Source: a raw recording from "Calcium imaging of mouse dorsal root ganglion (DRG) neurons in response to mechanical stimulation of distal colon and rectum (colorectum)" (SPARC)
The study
Mouse colorectum, spinal nerves and DRGs are kept alive together ex vivo in warm Krebs solution. The authors stimulate the colorectum mechanically (distension, mucosal shear) and then chemically, to find which DRG neurons respond and where they lie.

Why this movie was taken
One of many recordings in a systematic survey of ganglia. It shows the T13 DRG of a male mouse (23.8 weeks, saline group). The stimulus, read from the file name, is fluid flow along the colorectal lining; onset times are not recorded. VGLUT2 sensory neurons express GCaMP6f (brighter when calcium rises). Widefield. Top: fluorescence as deposited, reduced in size. Bottom: same field, aligned, each spot's rise over its baseline relative to its surroundings (black none, white 8%), lightly smoothed in space and time. It hides field-wide changes; focus shifts, movement or debris can light it up, and rings or crescents are probably dust. 175 frames, stated as 0 to 34.8 s, one kept in 12, so brief events can be missed. Scale not recorded; the record's pixel size and frame rate do not fit this file. Only a small share of the neurons serve the colon.

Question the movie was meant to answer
Do any neurons in this ganglion change calcium during mucosal shear, and if so which, where and when?

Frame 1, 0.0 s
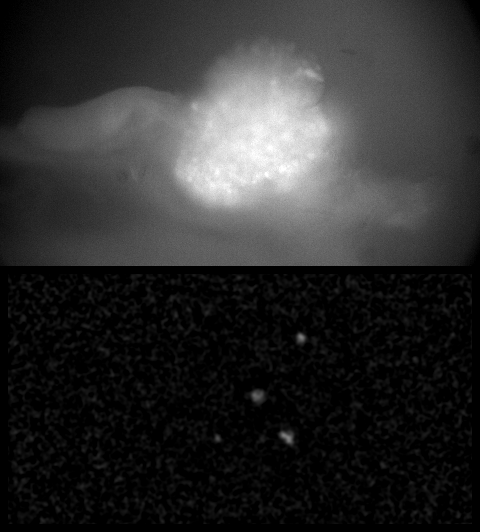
This T13 dorsal root ganglion holds the cell bodies of sensory neurons, packed into the bright, grainy mass, with paler tissue on either side that is probably nerve or root. Each neuron sends one axon branch to the periphery and one to the spinal cord. In colonic afferents, fluid shear over the mucosa can open mechanosensitive channels in the endings. The resulting spikes travel to the ganglion and can invade the soma, where voltage-gated channels admit calcium and GCaMP6f brightens. The experiment asks which VGLUT2 neurons do this; most here should stay quiet, since they serve skin, muscle or other viscera.

Four small sites already stand above their own baselines: one in the centre of the ganglion, one near its lower margin on each side, and one by the torn-looking upper edge. The round central site fits a single soma; the irregular lower one could be two adjoining cells. Their neurons probably hold raised calcium, either from spontaneous or injury-related firing or from flow that began before recording. Tissue shift is a rival explanation, especially at the edges. With stimulus onset unknown, none can yet be called shear-responsive. The rest of the ganglion glows without local rises, so its brightness reflects resting GCaMP6f and tissue autofluorescence, not activity.

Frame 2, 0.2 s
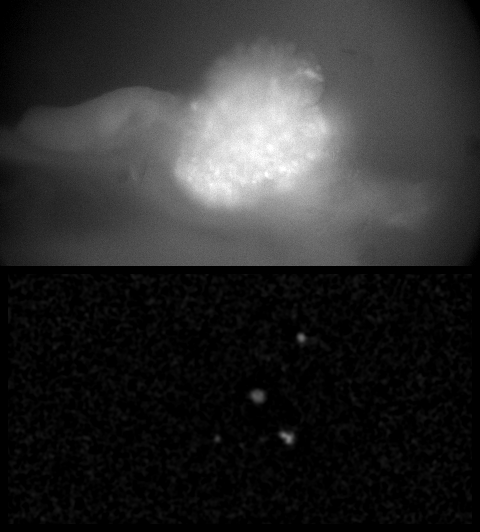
The same four sites hold their raised signal with no clear gain or loss, and no new neuron joins them, so no response begins in this interval. That is unsurprising over 0.2 s: in other neurons, calcium that has entered a soma takes from a good fraction of a second to seconds to be pumped out or taken up by organelles, so even a cell that had stopped firing could still glow. Steady signal therefore cannot separate continued spiking from slow clearance.

The central site keeps its compact, soma-sized outline, which favours one neuron with raised calcium. The irregular lower site now shows clearer lobes, supporting two or more adjoining cells. The upper site is the least secure, because it sits on the torn edge and a faint streak now extends beside it. The ganglion itself does not measurably shift, however, so wholesale tissue movement is not the cause.

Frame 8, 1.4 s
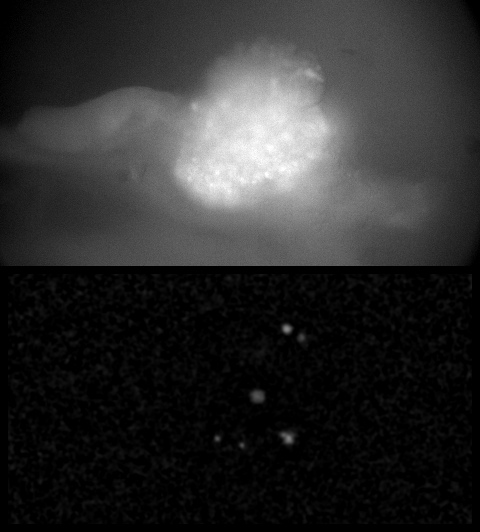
A neuron in the upper ganglion has probably just begun to fire. A compact, soma-sized site beside the older upper one is absent at 1.0 s, faint at 1.2 s and clear at 1.4 s. Calcium entering through voltage-gated channels during a spike or short burst would brighten GCaMP6f about this fast. The central site stays steady, arguing against a whole-ganglion shift, although local movement of the torn edge remains possible.

The older upper site dims gradually over the same second without moving, as expected if that soma is clearing calcium after firing. Its fade begins before its neighbour's rise, so this does not look like one object changing place. A second, much weaker site emerges more slowly near the lower margin, perhaps a small or deeper cell.

The central and irregular lower sites hold their signal, so continued firing is possible, but so is slow clearance. Without a flow onset, the new rise could be shear-evoked or spontaneous.

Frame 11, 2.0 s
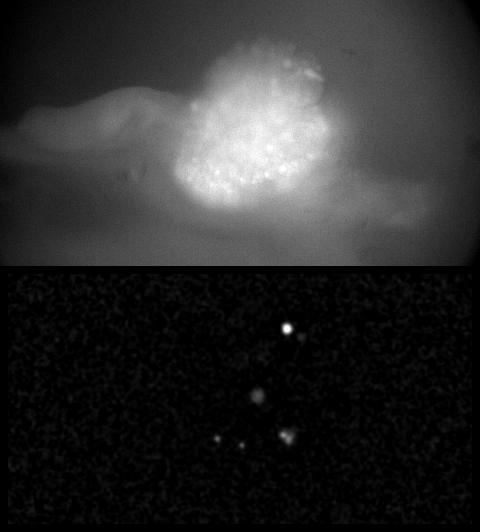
The upper neuron is still accumulating calcium, probably because it keeps firing. Its soma brightens at every step from 1.4 to 2.0 s and reaches the 8% ceiling of the display; in the unprocessed fluorescence it stands about 20% above its surroundings by 2.0 s, so the display hides most of the rise. In other recordings from mouse DRG, one spike usually lifts GCaMP6f by a little over 3%, the signal returns to baseline in 1 to 2 s, and closer spikes add up [PMC6513768]. A climb this large, lasting about a second, therefore fits a train of spikes better than the single spike I allowed earlier. The spot stays compact and in place, which weakens the movement explanation.

Its neighbour keeps fading and retains about a third of its starting signal, consistent with calcium clearance without renewed firing. In the irregular lower group, one lobe gains while the other holds or dims slightly, suggesting adjoining cells with separate calcium levels. The central soma declines slightly, and the two small lower sites gain a little. These differing time courses argue against a shared tissue shift, but do not link any cell to shear.

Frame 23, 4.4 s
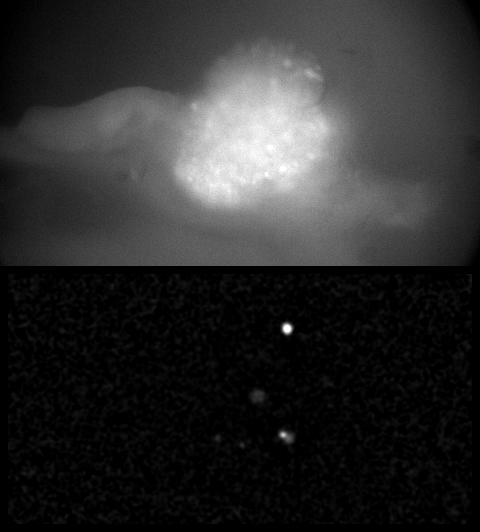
A small neuron near the lower margin, one of the four sites raised from the start and on the side away from the irregular group, probably fires a brief burst and then clears its calcium. Its soma brightens between 2.0 and 2.4 s, then fades over the next two seconds to about a quarter of that peak. A quick rise and slower decay fits spike-driven calcium entry followed by pumping and organelle uptake.

The upper neuron stays at the display ceiling. The unprocessed fluorescence shows why: it levels off at about 22% above its surroundings and stays there, so no decline is hidden. Given how quickly the small cell recovers, a level plateau suggests that spiking continues at a rate that balances clearance. Its neighbour has reached baseline.

In the irregular group, one lobe brightens and stays raised while the adjoining one dims, strengthening the case for separate cells. A very faint rise just inside this group, from about 2.4 to 4.2 s, may be a further weak cell. The central soma declines only slowly. This staggered activity shows no common onset that would point to shear.

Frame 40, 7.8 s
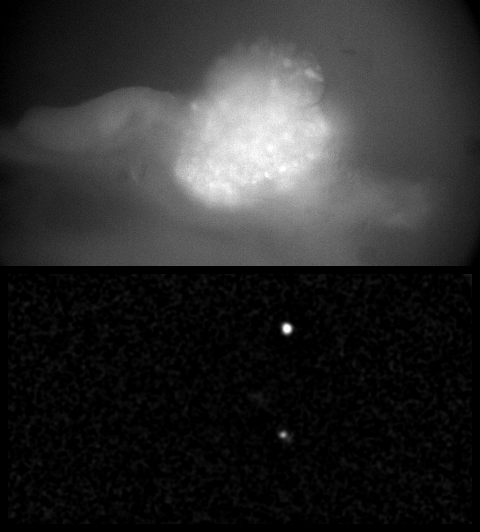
Most of the active neurons are now clearing calcium, and no new cell joins them. The central soma fades smoothly to about a third of its starting signal by 7.8 s, with no second rise. This favours slow clearance over the continued firing I had left open. Its decay is slower than the small lower cell's. Soma size is unlikely to explain that, because large DRG neurons tend to clear calcium faster than small ones, whereas mitochondria prolong recovery after large loads [PMC6709205]; a larger load or a few further spikes could apply here.

The two small lower sites have reached baseline or nearly so. In the irregular group, the dimmer lobe falls by half, while its neighbour stays almost level from about 4.8 to 7.4 s before dipping. A level signal while other cells clear favours continued low-rate firing in that neighbour.

The upper neuron stays at the display ceiling, and in the unprocessed fluorescence it declines only from about 22% to 20%. Sustained firing is therefore likely, though calcium overload in a cell damaged near the torn edge could look the same. Shear remains an unproven cause.

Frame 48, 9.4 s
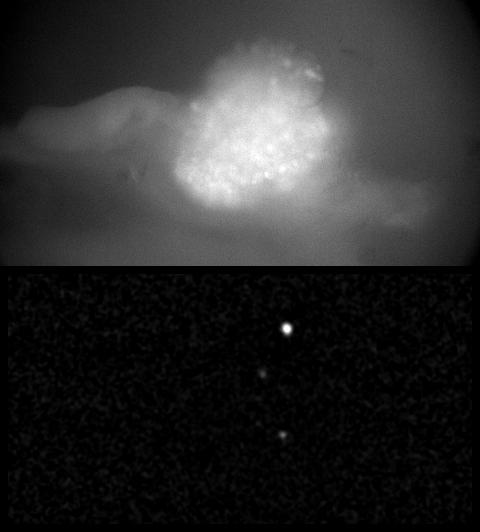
Another neuron probably starts to fire weakly, deep to the torn edge between the upper neuron and the fading central soma. Its compact site is absent at 8.0 s, just visible at 8.4 s, climbs until about 9.2 s and then levels off, well below the display ceiling. It lies clear of the central soma's last trace, which has almost gone by 9.4 s, so this is a different cell and not a second rise in that one. A small, gradual climb fits a few spikes at low rate, each adding calcium before the last is cleared, or a deeper cell blurred by overlying tissue. The tissue neither shifts nor sharpens measurably as the signal grows, so refocusing is an unlikely cause. An even fainter rise appears inward from the irregular lower group from about 8.8 s, too close to background to call on its own.

The brighter lower lobe now dims clearly and its partner has almost vanished, favouring clearance over the continued firing I left open. The upper neuron stays at the ceiling without shrinking. One weak recruit, while others decay, still shows no shared onset that would indicate shear.

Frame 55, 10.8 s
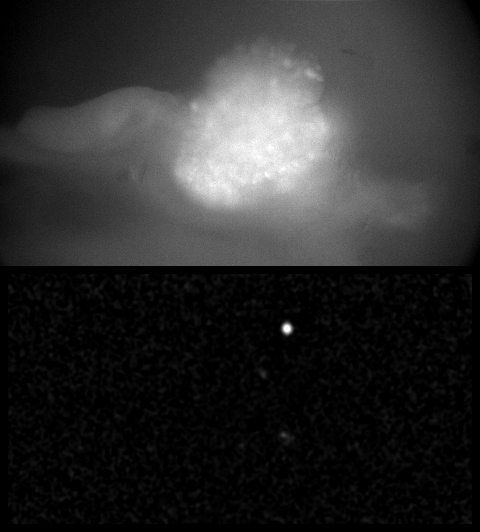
The weakly recruited neuron below the torn edge has probably stopped firing and is clearing its calcium. Its signal peaks near 9.8 s, holds briefly, then falls by about 40% by 10.8 s. A rise, short plateau and fall fit a brief, low-rate burst. The ganglion does not shift or change sharpness along with this signal, so focus drift is an unlikely rival.

The weaker of the two small lower cells, active at the start and silent since, probably fires a few spikes again: its compact site rises from about 9.4 s, peaks near 10.0 s and then drops back part of the way.

In the irregular lower group, the bright lobe keeps fading, while a faint patch emerges against its outer side from about 10.0 s. It lies where the earlier partner lay, so that cell has probably taken up a little calcium again, although light spreading from the brighter lobe could add to it.

The upper neuron stays at the display ceiling, with little change in the unprocessed fluorescence, so clearance has not begun there. No coordinated recruitment points to shear.

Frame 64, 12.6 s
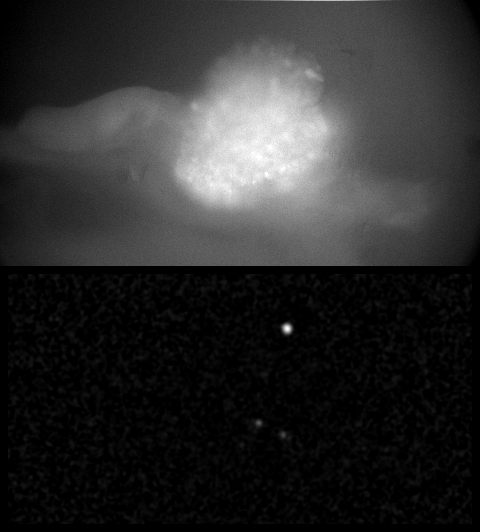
The upper neuron has probably stopped or slowed its firing and begun to clear its calcium. In the unprocessed fluorescence a nearly level plateau of about ten seconds bends downward near 11.4 s, from about 19% above the surroundings to about 15% by 12.6 s; its saturated core shrinks and softens a little later, from about 12.0 s. This weakens the irreversible overload from injury that I had allowed.

Another neuron, inward from the irregular lower group, probably starts to fire at the spot of the faint rise near 9 s. Its compact site appears at about 11.6 s and keeps brightening to 12.6 s, a modest rise that fits a few spikes. In the irregular group, the outer patch fades while the main lobe gains about 40% between 11.6 and 12.0 s and loses it again by 12.6 s, as one or a few renewed spikes would produce.

The ganglion stays in place throughout, so movement does not explain these changes. The weakly recruited neuron is close to baseline. Two small gains starting together as the upper neuron begins to clear could reflect a shared change in input, but chance is as likely, and this does not identify a shear response.

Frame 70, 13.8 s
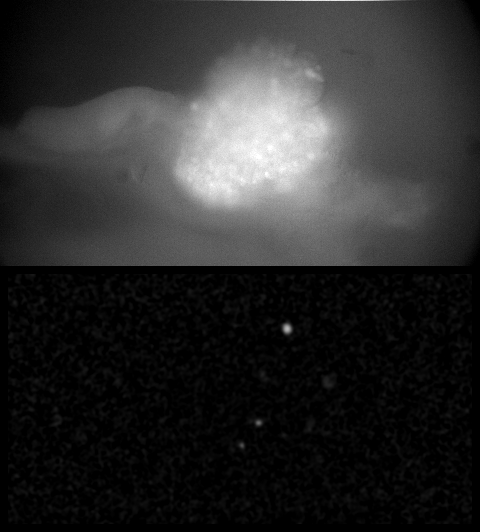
The upper neuron continues to clear calcium, supporting my earlier reading that its firing has slowed or stopped. Its soma drops below the display ceiling and dims steadily to 13.8 s while staying compact and in place. It still holds a large signal over a second after leaving the ceiling, as expected if a long spike train loaded organelles that release calcium slowly. The last lobe of the irregular group nears baseline.

The weaker of the two early small lower cells, at the lower margin beyond the inward cell, probably fires a few more spikes: its site climbs from about 12.8 s until about 13.4 s, then levels. The inward cell gains slightly more signal, so weak firing probably persists there.

A broader site grows from about 13.2 s on the ganglion's flank. It is round, about as wide as the central soma, and brightens without a dark partner beside it; the tissue there neither moves nor sharpens. A large or deeper neuron with a weak rise is therefore likelier than refocusing or movement, though its place at the steep tissue margin keeps it less secure. Shear remains unproven, because onsets are still staggered.

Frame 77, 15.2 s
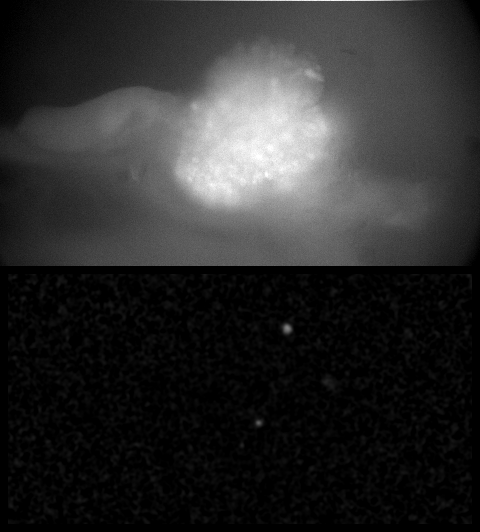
The ganglion is mainly clearing calcium now, and no new neuron joins. The small neuron at the lower margin has probably stopped firing: its signal sinks steadily from about 14.0 s and is barely above background by 15.2 s, so its rise, short plateau and fall together last under three seconds, as expected for a brief burst with a small calcium load. The inward cell close by keeps most of its signal. Clearance at the small cell's rate would have dimmed it more, so a low rate of continued firing is likely, though a slower-clearing soma would look similar.

The upper neuron dims only gradually and remains the strongest site, which supports a large load being released slowly from organelles, perhaps with some residual spiking.

The flank site brightens until about 14.2 s and then loses about half its signal by 15.2 s. That rise and fall occurs without a matching rise and fall in sharpness, so a neuron that gained calcium briefly explains it better than focus drift. Cells still end their activity at separate times, giving no sign of a common shear response.

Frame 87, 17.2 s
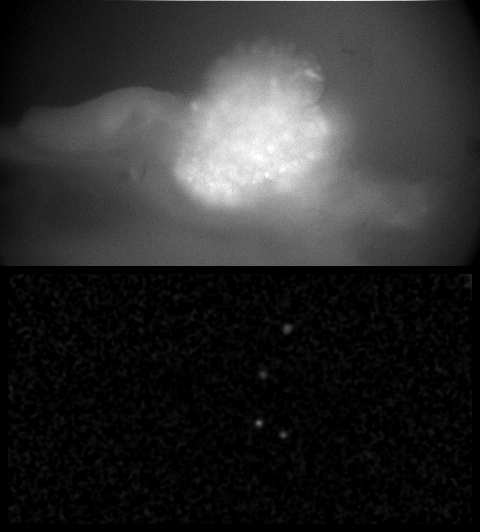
Two neurons that were active earlier probably fire again, about half a second apart. The weakly recruited neuron, below the torn edge, is near background at 15.8 s, faint at 16.2 s, clear by 16.6 s, then level or slightly dimmer by 17.2 s, as a few spikes would produce. The bright lobe of the irregular lower group, which had returned to baseline, emerges again at about 16.8 s and is still gaining calcium at 17.2 s. Each reappears at its own earlier position, so repeated bursts in a few cells describe the activity better than recruitment of new ones.

The inward cell holds its signal and ends slightly brighter, which clearance alone cannot explain, so low-rate firing is now favoured there. The upper neuron keeps losing calcium slowly, and the flank site returns to background, completing a rise and fall of about three seconds that a brief burst would give. Sharpness stays level while compact sites rise and fall separately, which argues against focus as the cause. Two nearby onsets are suggestive, yet without flow timing they could be chance.

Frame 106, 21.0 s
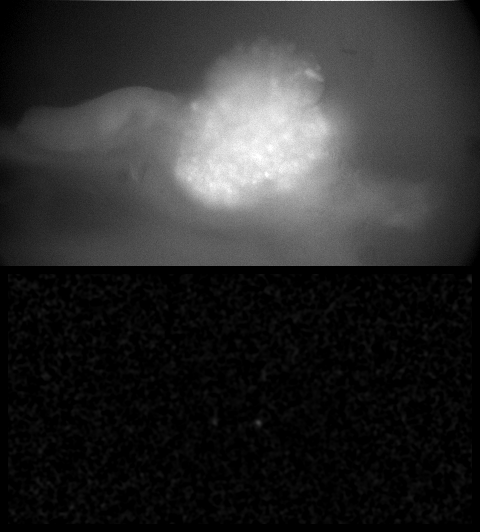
The ganglion is returning toward rest, with only the inward cell still clearly holding raised calcium. The upper neuron nearly finishes clearing: its soma dims steadily, is faint by 19.2 s and has almost gone by 21.0 s, so even this large load was reversible. The bright lobe of the irregular group holds its signal until about 18.4 s, then loses it by 19.8 s, a brief episode that fits a short burst. The upper neuron loses no more over that second than before it, so a shared focus change is not needed to explain the lobe's fall.

The inward cell dims but recovers slightly near 20.4 s, nine seconds after its onset, keeping low-rate firing the likelier explanation. The weakly recruited cell fades, then recovers partly near 19.0 and again near 20.4 s, which single further spikes could produce, though the changes are close to background. A faint site appears at 21.0 s on the inward cell's other side, but one frame cannot establish a response. Nothing here points to a shared response to shear.

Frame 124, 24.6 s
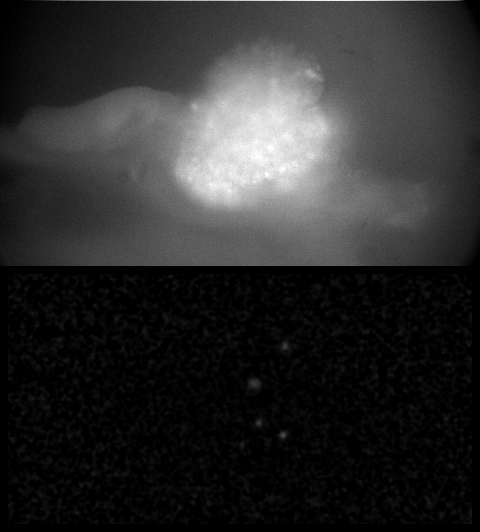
The ganglion is active again: several neurons gain calcium within about 2.5 s, probably from short bursts of firing. A cell near the torn upper edge appears by 22.2 s, dips slightly, strengthens to about 23.6 s and then partly holds, as repeated spikes would produce. The bright lobe of the irregular lower group, beside the inward cell, fires for at least the third time: it emerges at about 22.8 s and climbs to about 23.8 s.

From about 24.2 s a broader mid-ganglion site appears, probably a larger or deeper soma, and the inward cell returns after reaching baseline near 23.0 s. The inward cell therefore fires intermittently, rather than continuously as I favoured earlier. The weaker small lower cell also gains briefly, peaking at 24.2 s. The faint site on the inward cell's other side rises twice, near 21.2 and 22.4 s, and lasts until about 24.0 s, so it was probably a weak response of a real cell.

The mid-ganglion, inward and small lower gains fall within about half a second, which could reflect shared input, but also chance. The upper-edge cell and the lobe started earlier, so shear remains unproven.

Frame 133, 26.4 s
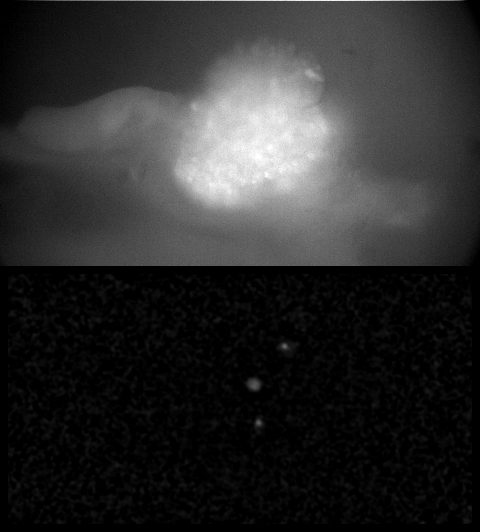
The ganglion's remaining active neurons probably keep firing while others clear. The mid-ganglion cell gains calcium until about 25.6 s, then holds it. Its signal fills a round, better-defined outline, favouring one large soma over the deep, blurred cell I had allowed. The inward cell also climbs, to about 26.0 s, as renewed spiking would produce. The bright lobe of the irregular group fades from 24.8 s and is at background by about 26.0 s, so its burst has probably ended.

The small cell on the inward cell's other side, faint near 21 to 24 s, fires again: it rises between 25.2 and 25.6 s, weakens by 26.0 s and is almost gone by 26.4 s. So brief a rise fits one or a few spikes with a small calcium load.

The upper-edge neuron dips, then strengthens from 25.8 s, suggesting another burst, although the faint flare beside it at 26.4 s could be tissue movement. Sharpness does not change, and cells gain, hold or lose signal separately, which argues against focus. These overlapping rises are compatible with shared input, but shear remains unproven.

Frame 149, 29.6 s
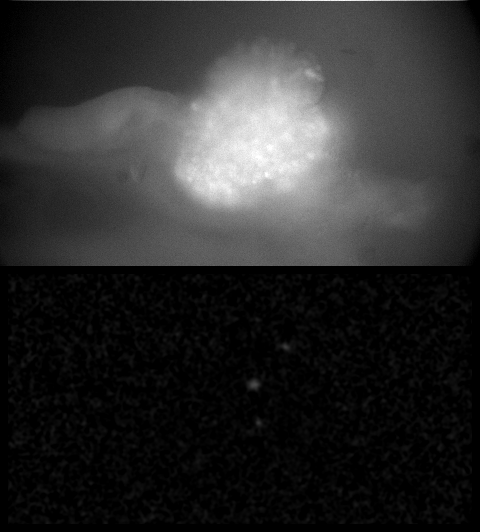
The three active neurons probably reach the end of their bursts and begin clearing calcium together. The upper-edge cell first gains more, peaking near 28.2 s, supporting the renewed burst suggested earlier; its signal becomes compact and loses the flare beside it, so movement explains that cell less well. The mid-ganglion soma dips near 26.8 s, recovers to a peak near 28.0 s and then declines slowly, as a large cell with a sizeable calcium load could, while the smaller inward cell dims more clearly toward background.

The small cell on the inward cell's other side fires a third time: it appears at about 27.0 s, peaks near 27.4 s and is almost gone by 28.6 s, which fits one or a few spikes at intervals of about two seconds.

All three persistent cells turn downward within about 0.4 s of each other, near 28.2 s, but then fall at different rates: the upper-edge cell loses more than half its signal by 29.6 s and the mid-ganglion soma only about a quarter. Waning shared input could do this, but so could chance, and without flow timing it cannot be tied to the end of shear.

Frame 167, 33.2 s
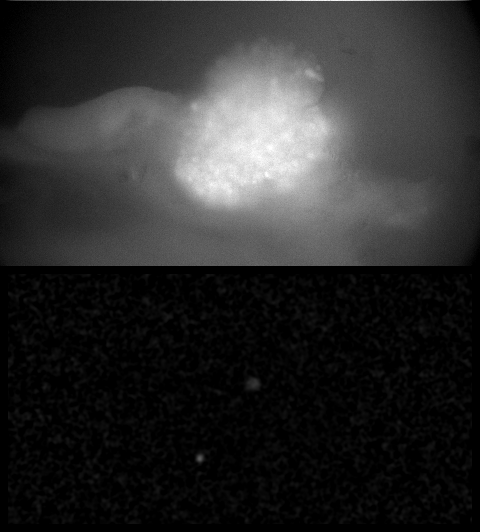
A small neuron at the ganglion's lower margin, well away from the inward cell, probably begins to fire. Its compact soma is clear by 32.0 s, holds at 32.6 s and brightens by 33.2 s. This stepwise gain fits a few spikes, each adding calcium before the last load is cleared. The mid-ganglion soma dims over the last 0.6 s as this one gains, so a common focus change cannot easily explain both.

The small cell on the inward cell's other side fires once more, from about 30.8 to 32.0 s with a peak near 31.2 s, again a brief rise that fits one or a few spikes. The upper-edge and inward cells finish clearing calcium, reaching background by about 32.0 s, which supports the end of their bursts. The mid-ganglion soma instead dips at 30.0 s and again at 31.4 s, recovering each time, then fades without reaching baseline. I was probably too quick to say its burst had ended, as occasional further spikes could top up its calcium.

One new onset as others fall silent again shows separate timing, so nothing yet ties this activity to shear.

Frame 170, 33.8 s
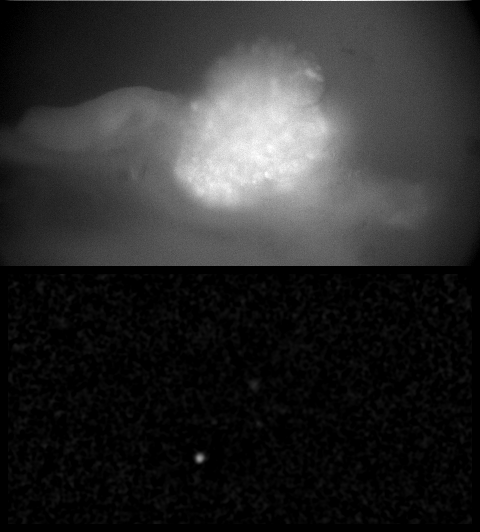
The small lower-margin neuron is still accumulating calcium, so it is probably still firing. Its compact soma brightens at each step through 33.8 s, without moving and without reaching the display ceiling. Its GCaMP6f signal has grown in two steps since the cell became clear at 32.0 s, with the larger one now. That is longer than one spike should give and supports the series of spikes suggested earlier, although the display's smoothing stretches the rise a little.

The mid-ganglion soma loses signal steadily and is down to about 40% of its peak by 33.8 s. With no new recovery, calcium clearance now seems to outpace any further spiking. The opposite trends argue against a uniform brightness change, though a focus change could affect cells at different depths differently.

The inward cell, at background since about 32.0 s, shows a faint rise from about 33.4 s that is still too close to background to call a response. One cell firing while another recovers still does not identify a shear response.

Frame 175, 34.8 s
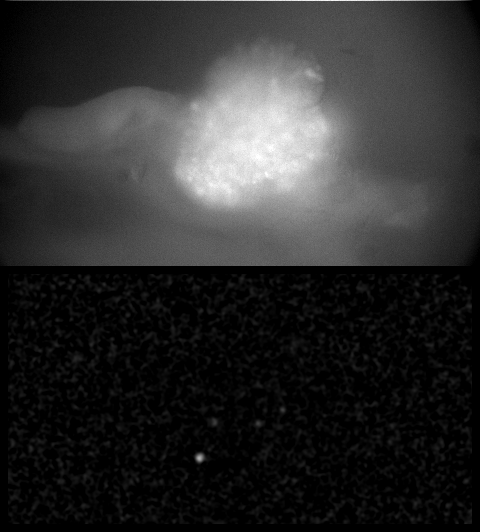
The small lower-margin neuron keeps its calcium high as the recording ends. Its soma neither climbs nor clearly fades, so spiking now roughly balances clearance, or has just stopped. The mid-ganglion soma almost finishes clearing, coming close to background by about 34.6 s.

Two earlier cells probably begin to fire again. The inward cell, too close to background to call at 33.8 s, strengthens steadily, so this now looks like a third episode. The small cell on its other side grows slowly from about 34.0 s, as a few spikes would produce. A third site, just inside the irregular group where a very faint rise appeared near 3 s, brightens mainly from 34.6 s and is too brief to judge, because background noise also rises in the last frame. Sharpness does not change, so focus is an unlikely cause.

Across the movie, several neurons probably change calcium, in staggered bursts from under two to about 18 s, and many of the later rises come from cells that were already active earlier. Without flow timing or a no-flow control, spontaneous firing remains possible, and none can be assigned to mucosal shear.

